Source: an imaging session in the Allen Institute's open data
# The picture on the screen sets the level of inhibitory activity in the visual cortex of a mouse that has stopped working

Seven minutes into an hour-long visual task, this mouse gave up licking for water and began to run. It ran almost without pause for the remaining 53 minutes, about 530 metres. All the while, the inhibitory neurons of its primary visual cortex rose and fell together in swells lasting tens of seconds.

Such swells look like arousal. Here, about half of their variation came from which picture was being flashed. One of eight photographs lifted three quarters of the inhibitory cells. The cells it lifted most tended to be those that also gained most on a blank screen. In the top of this cortex, while the mouse runs, much of the inhibitory network seems to be held down by flashed pictures, and by some pictures far more than others.

## The circuit and the experiment

Cortical inhibitory neurons fall into several families, known from other work. Parvalbumin cells inhibit the bodies of excitatory neurons. Somatostatin cells inhibit their dendrites and also inhibit other interneurons. VIP cells mainly inhibit somatostatin cells. Layer 1, just under the surface, has its own interneurons, including neurogliaform cells. Because these families inhibit one another, a stimulus that drives one can silence another.

In this adult male mouse, inhibitory neurons of all families carried the calcium indicator jGCaMP8s. A two-photon microscope followed 604 of them, about nine times a second, in a column 400 µm wide. Eight planes ran from 39 to 325 µm deep, through layer 1 and layer 2/3. The family of each cell is unknown. "Activity" below means fluorescence relative to the cell's own average during the long run, after subtracting about 80% of the glow from the surrounding mesh of inhibitory fibres.

The mouse was held by the head and free to run on a disc. It was at a late stage of training in change detection, so the pictures were presumably familiar. A photograph appeared for a quarter of a second, followed by half a second of grey. It repeated, typically for nine seconds, until another replaced it. Licking after a change earned water. Five minutes of grey screen came before and after the task, and a short repeated film ended the session.

The mouse caught 7 of the first 19 scored changes, mostly while standing still and amid many premature licks, and none of the next 312. Unless stated otherwise, the numbers come from 50 minutes of steady running with 290 changes, no licks and no rewards.

## One picture lifts most of the network

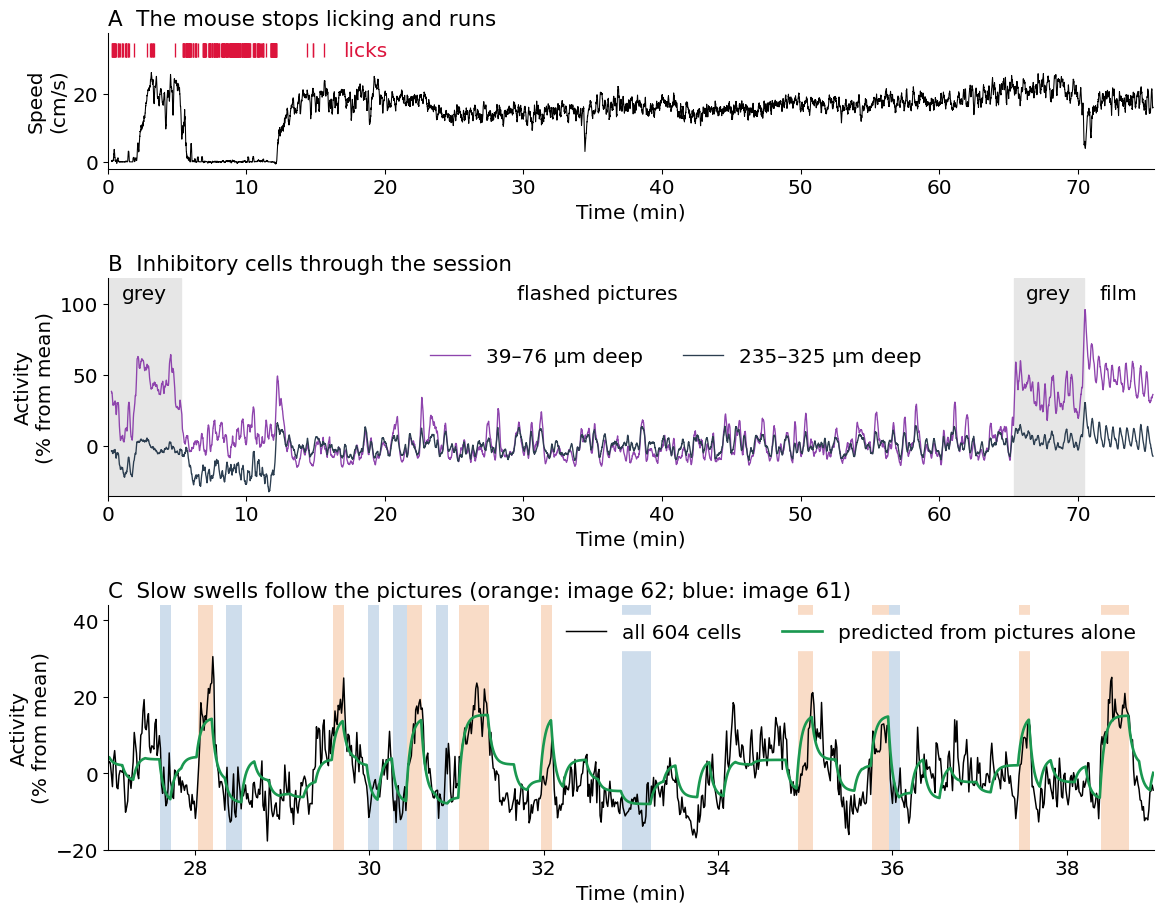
The slow swells (panel C) followed the sequence of pictures. Picture identity, smoothed over about three seconds, predicted 48% of the flash-to-flash variance in average activity in held-out stretches of the session. The modest variations in running speed predicted none.

Each picture had its own level. By the seventh to tenth flash, image 62 of the Allen set held the population 11% above its mean, and image 61 held it about 7% below. This spread of 19 points compares with at most 7 when the picture sequence was shifted in time. The eight levels were nearly the same in both halves of the run (correlation 0.95).

Image 62 raised the population on 34 of its 35 appearances. Compared with the other pictures, it significantly lifted 459 cells (76%) and lowered 58 (10%). The typical cell was lifted at every depth, most strongly at 150–200 µm.

Several dull explanations fail. The mouse ran at 16 cm/s during image 62, just as it did during two pictures that raised activity by only 2–3%. The difference persisted in the grey gaps, so it was not screen light leaking into the microscope. It was larger in cell bodies than in the surrounding mesh of fibres, and it appeared with or without correction for that mesh.

The other half of the variance remains unexplained. It was shared by nearly all cells, and swells about as large, though briefer, continued on the blank screen after the task. This part may well be arousal, which other work links to the activity of acetylcholine and noradrenaline fibres even during running (Reimer and colleagues, 2016). No pupil measurements were available here, so an effect of the pictures on the pupil or on arousal also remains possible.

## The slow climb may be calcium rather than firing

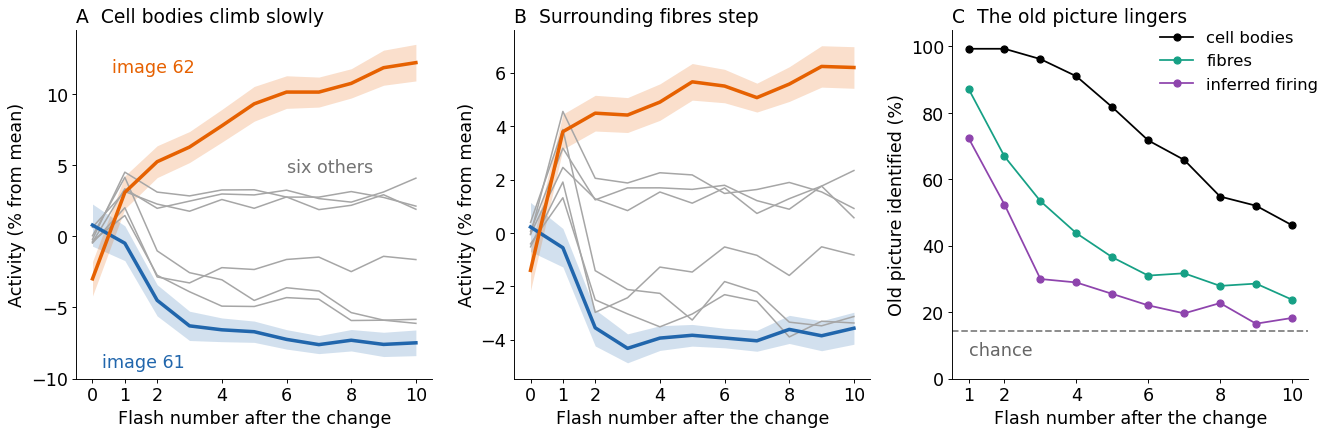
Under image 62, the cell bodies kept brightening for ten flashes (panel A). After it was replaced they faded just as slowly, with an excess of 15% at the first flash of the next picture and about 5% at the fifth.

Every picture left such a trace. The pattern across cell bodies identified the previous picture 82% of the time three seconds after a change, and 46% of the time after nearly seven seconds, against a chance level of 14% (panel C). The trace was a fading copy of the old pattern. Adaptation would have left its negative. Cells near the surface were slowest, with a median time constant of 4 seconds in layer 1, 3 seconds at middle depths and 1.5 seconds below 200 µm.

This looks like a short-term memory, but the surrounding fibres argue against that reading. They also belong to inhibitory cells, yet they completed about three quarters of their rise by the second flash (panel B), when the cell bodies were only about halfway. And the cells that followed pictures slowly were also slow in their own private fluctuations (rank correlation 0.68), which lasted about two seconds, so the slowness seems to belong to each cell.

The likeliest account is that firing moves quickly to a level set by the picture and stays there, while calcium builds up and clears slowly in the cell body. Firing inferred from the calcium signal did jump at the first flash, and it identified the old picture only 26% of the time at three seconds. But that inference treats each cell's slow decay as calcium from the outset, so it cannot exclude firing that itself builds and fades slowly.

## Two groups of cells take turns

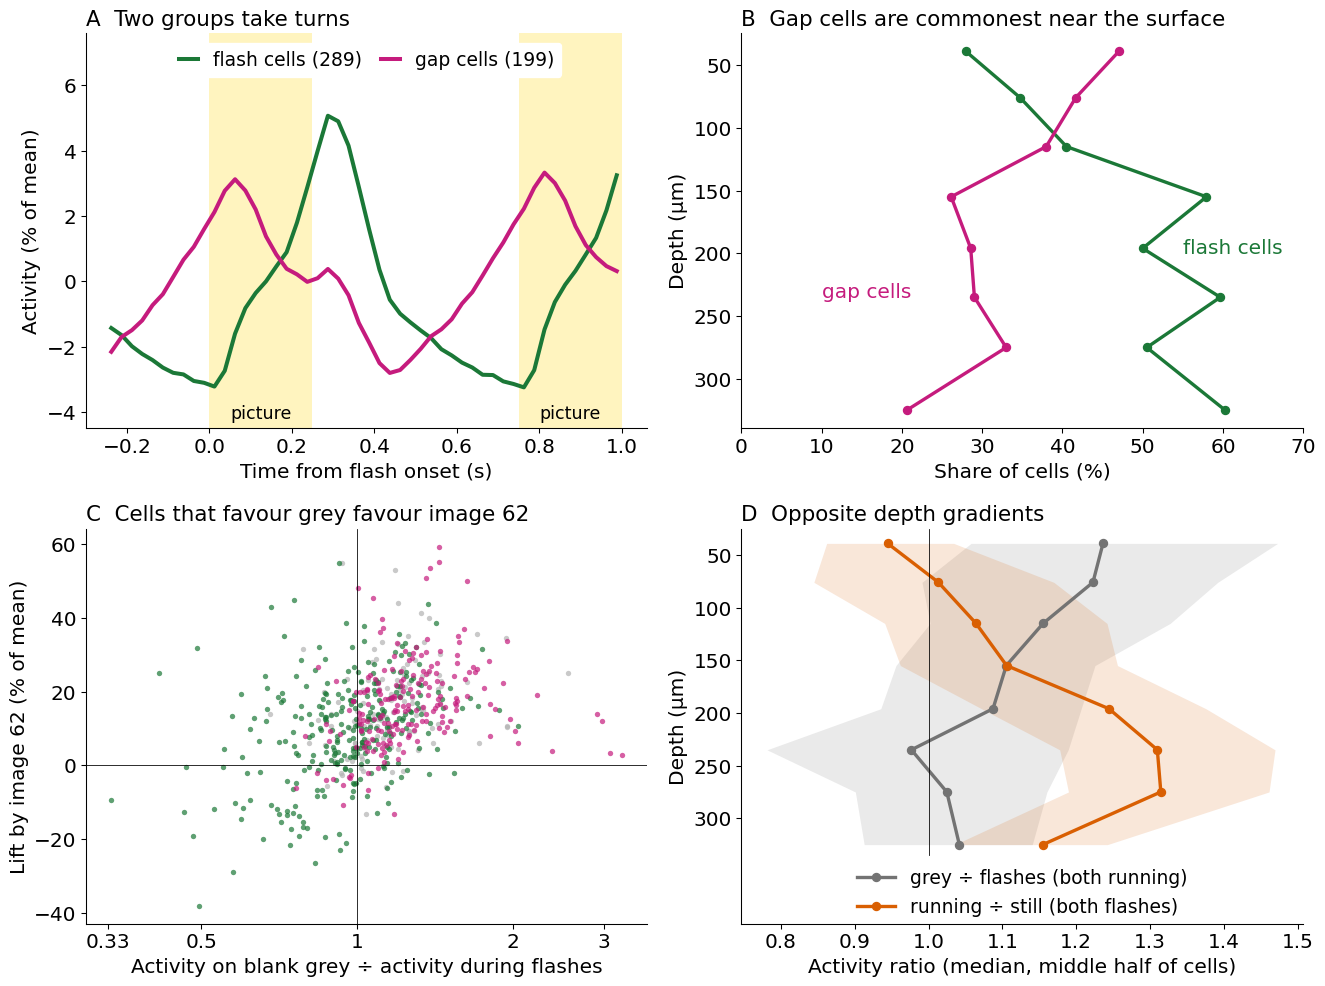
Within each flash cycle, the cells peaked at one of two moments (panel A). Nearly half, 289 cells, began to rise within about 50 ms of picture onset and peaked at 0.29 seconds, just after the picture vanished. I call these flash cells. A third, 199 cells, climbed through the grey gap, peaked 0.06 seconds into the next picture and then fell until 0.44 seconds. I call these gap cells. The average swings were 8% and 6% of mean fluorescence. The remaining 116 cells mixed the two patterns, so the groups are the ends of a continuum.

A cell's place on that continuum was very stable, correlating at 0.98 between halves of the run. Gap cells made up 47% of the shallowest plane and 21% of the deepest, while flash cells rose from 28% to 60% (panel B). Subtracting the fibres' glow in full made the two groups about equal in number but left this gradient intact.

The alternation did not need running. During the early minutes of standing still, 86% of gap cells and 81% of flash cells kept their pattern, at about half the size. The climb through the gap was also present in the uncorrected fluorescence of every gap cell, though the fall during the picture showed in only about half of them before correction for the fibres.

In the same task, identified VIP cells ramp up between familiar pictures and are suppressed at picture onset (Garrett and colleagues, 2020). Many gap cells are therefore probably VIP cells. Their abundance at 39 µm suggests that resident layer 1 interneurons do the same. Flash cells are probably mostly somatostatin and parvalbumin cells. Whatever their identity, the ramp here continued for 50 minutes without a single reward, so it does not require a mouse that is working for water.

## A blank screen frees the upper cells

When the flashes ended, the gap cells kept rising for about four seconds and then stayed high. Over the final five minutes of grey, 89% of them were more active than during the preceding flashes, by a median of 21% across the group, or 23% at matched running speed. Flash cells as a group did not change. The median gain was 23% in layer 1 and only 2% below 200 µm (panel D, grey). The grey period an hour earlier picked out the same cells (rank correlation 0.85), which rules out slow drift as the cause.

This depth gradient appeared only during running. In the minute and a half that the mouse stood still on the opening grey screen, gap cells were again about 22% more active than during flashes at rest, but the median gain across all cells was 7–9% at every depth.

The gap cells' ramp between pictures may thus be simply the beginning of a recovery that each new flash cuts short. It need not be a prediction of the next flash, although no flashes were omitted here to test this.

The blank screen also offers a clue to image 62. The more a cell favoured grey, the more image 62 lifted it (rank correlation 0.42, panel C; 0.26 after allowing for how strongly each cell joins any swell). For the other seven pictures the plain correlation lay between −0.31 and 0.18. Of the 58 cells that image 62 lowered, 47 were flash cells, and the 58 were typically 18% less active on grey as well. Each flash of image 62 also raised the flash cells by only 4%, against 7% for the two most effective pictures, although this shortfall vanished when every fast signal shared with the fibres was removed.

My guess is that image 62 offers little contrast in the patch of visual field that this column serves. It would then fail to recruit a small set of suppressing cells, and the rest would be released. Other work supplies the parts. In visual cortex, somatostatin cells prefer high contrast, whereas VIP cells prefer low contrast and are often suppressed by high contrast (Millman and colleagues, 2020). In auditory cortex, somatostatin cells strongly inhibit layer 1 interneurons (Abs and colleagues, 2018).

The guess is incomplete. Among the other seven pictures, those that drove the flash cells harder held the population higher, not lower (correlation 0.9), gap cells included, as shared excitation would predict. Of the 122 cells that lost more than a tenth of their activity on grey, about half were still significantly lifted by image 62, so it is more than a stand-in for a blank. Nor did all visual stimulation hold the upper cells down, since the film raised layer 1 cells a median 28% above their level during flashes. The pictures themselves were not available to inspect.

## During flashes, running favours the deeper cells

Running acted along the opposite depth gradient (panel D, orange). Below 200 µm, 91% of cells were more active during the long run than during the early still period, with a median gain of 25%. At middle depths the gain was 14%. In layer 1 there was none, with a median change of −3%. Leaving out moments of licking did not remove this gradient.

Layer 1 cells were not indifferent to the animal's state. On the opening grey screen they gained 14% with running, about as much as deeper cells did. And in the first 15 seconds of the long run, at only 7 cm/s, they were 42% more active than they would be minutes later at 18 cm/s. Their response marked the transition and then faded.

The two gradients in panel D are therefore one effect seen from two sides. Neither flashes alone nor running alone favoured any depth, but together they shifted activity from the upper cells to the deeper ones.

Running is known to affect interneurons differently depending on cell type and visual context. Somatostatin cells, for example, gain much more from it during visual stimulation than in darkness (Pakan and colleagues, 2016). A plausible mechanism here is that running excites cells at all depths, but during flashes it also strengthens the inhibition sent up to layer 1, cancelling the gain there. This is the least secure finding. It rests on one switch on grey and one during the task, when the mouse also stopped working, and a small shift in focus with posture could contribute.

## The cells and the legs both register changes that earn no lick

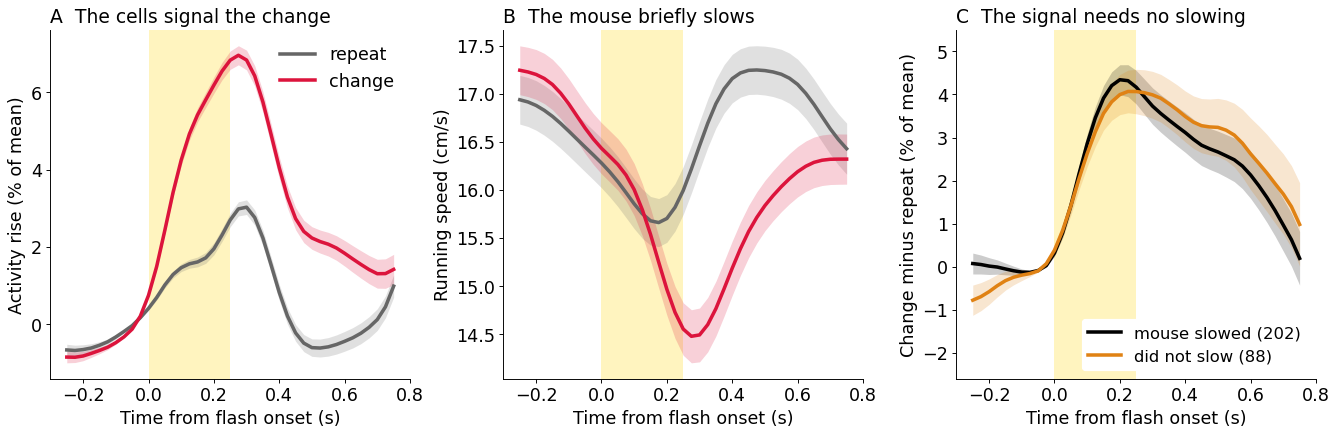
A new picture raised population activity by 5.8%, against 2.0% for the repeat just before it (panel A). The response was significantly larger in 369 cells (61%) and smaller in only three. That share was the same at all depths, and the enhancement appeared for all eight pictures. Even the gap cells gained about 2 points. The population distinguished a single change from a repeat with 89% accuracy on held-out trials. At 42 sham changes, when the picture stayed the same, there was no enhancement.

The surrounding fibres were enhanced just as much, so some cell bodies may only borrow the signal from them. The share of enhanced cells fell to 44% when the fibres' glow was subtracted in full, and to 19% when every fast signal shared with them was removed, which probably discards some of the cells' own response too.

The mouse reacted as well. It slowed by 1.8 cm/s after a change (panel B), compared with 0.1 cm/s after a sham change. Even ordinary flashes moved its speed by about 1 cm/s in time with the screen. So the 312 consecutive misses did not come from an animal that had stopped seeing the pictures. The slowing did wane, from 2.5 cm/s in the first third of the run to 1.1 cm/s in the last, while the neural enhancement fell from 4.8 to 3.3 points.

The slowing did not cause the neural signal. The signal reached half its size at about 0.1 seconds and the slowing at about 0.2. The signal was also just as large on the 88 changes without slowing as on the 202 with it (panel C). By the same token, its size did not predict whether the mouse would slow.

The simplest mechanism is that a new picture recruits excitatory inputs that have not been adapted by repetition, and interneurons pool them. The enhancement did not grow with the number of preceding repeats, from 10 to 31 (rank correlation 0.06), so any such adaptation seems complete within ten flashes.

## Shared fluctuations span the column

With the average picture responses set aside, 88% of cell pairs still fluctuated together, and distance mattered little. Cells in different planes correlated at 0.18 when within 75 µm of each other sideways, and at 0.15 when more than 250 µm apart, a small difference but larger than any produced by shuffling positions. Depth mattered somewhat more, with correlations falling from 0.19 within a plane to 0.13 across 200 µm or more. Subtracting the fibres' glow in full lowered these values by about a third but kept their order. Neighbours were hardly more alike than distant cells in their picture preferences (0.37 against 0.35).

Gap cells were more tightly coupled to each other (0.22) than flash cells were (0.16). The two groups also correlated positively with each other, at about 0.15. If they do oppose each other within each flash, a common input outweighs that opposition over seconds. Widely branching neuromodulatory fibres and shared excitation are both candidates.

This common drive did not erase the differences between cells. From the second flash onward, the population identified the current picture at least 99% of the time, and gap cells alone reached 97% at the sixth flash. Cells that dip at each flash still carry a precise record of what was shown.

## What this session adds

In one column of one mouse, the overall activity of inhibitory cells depended strongly on which familiar picture was repeating. For seven pictures that level followed the size of the flash response, while an eighth lifted the network far above the rest. The alternation between cell groups, the picture code and the change signal all carried on long after the mouse stopped working. What this meant for excitatory neurons is unknown, because more activity in interneurons that inhibit other interneurons can mean less inhibition overall. Identifying the few dozen cells that image 62 turns down would test the proposed circuit: they should be mostly somatostatin cells.

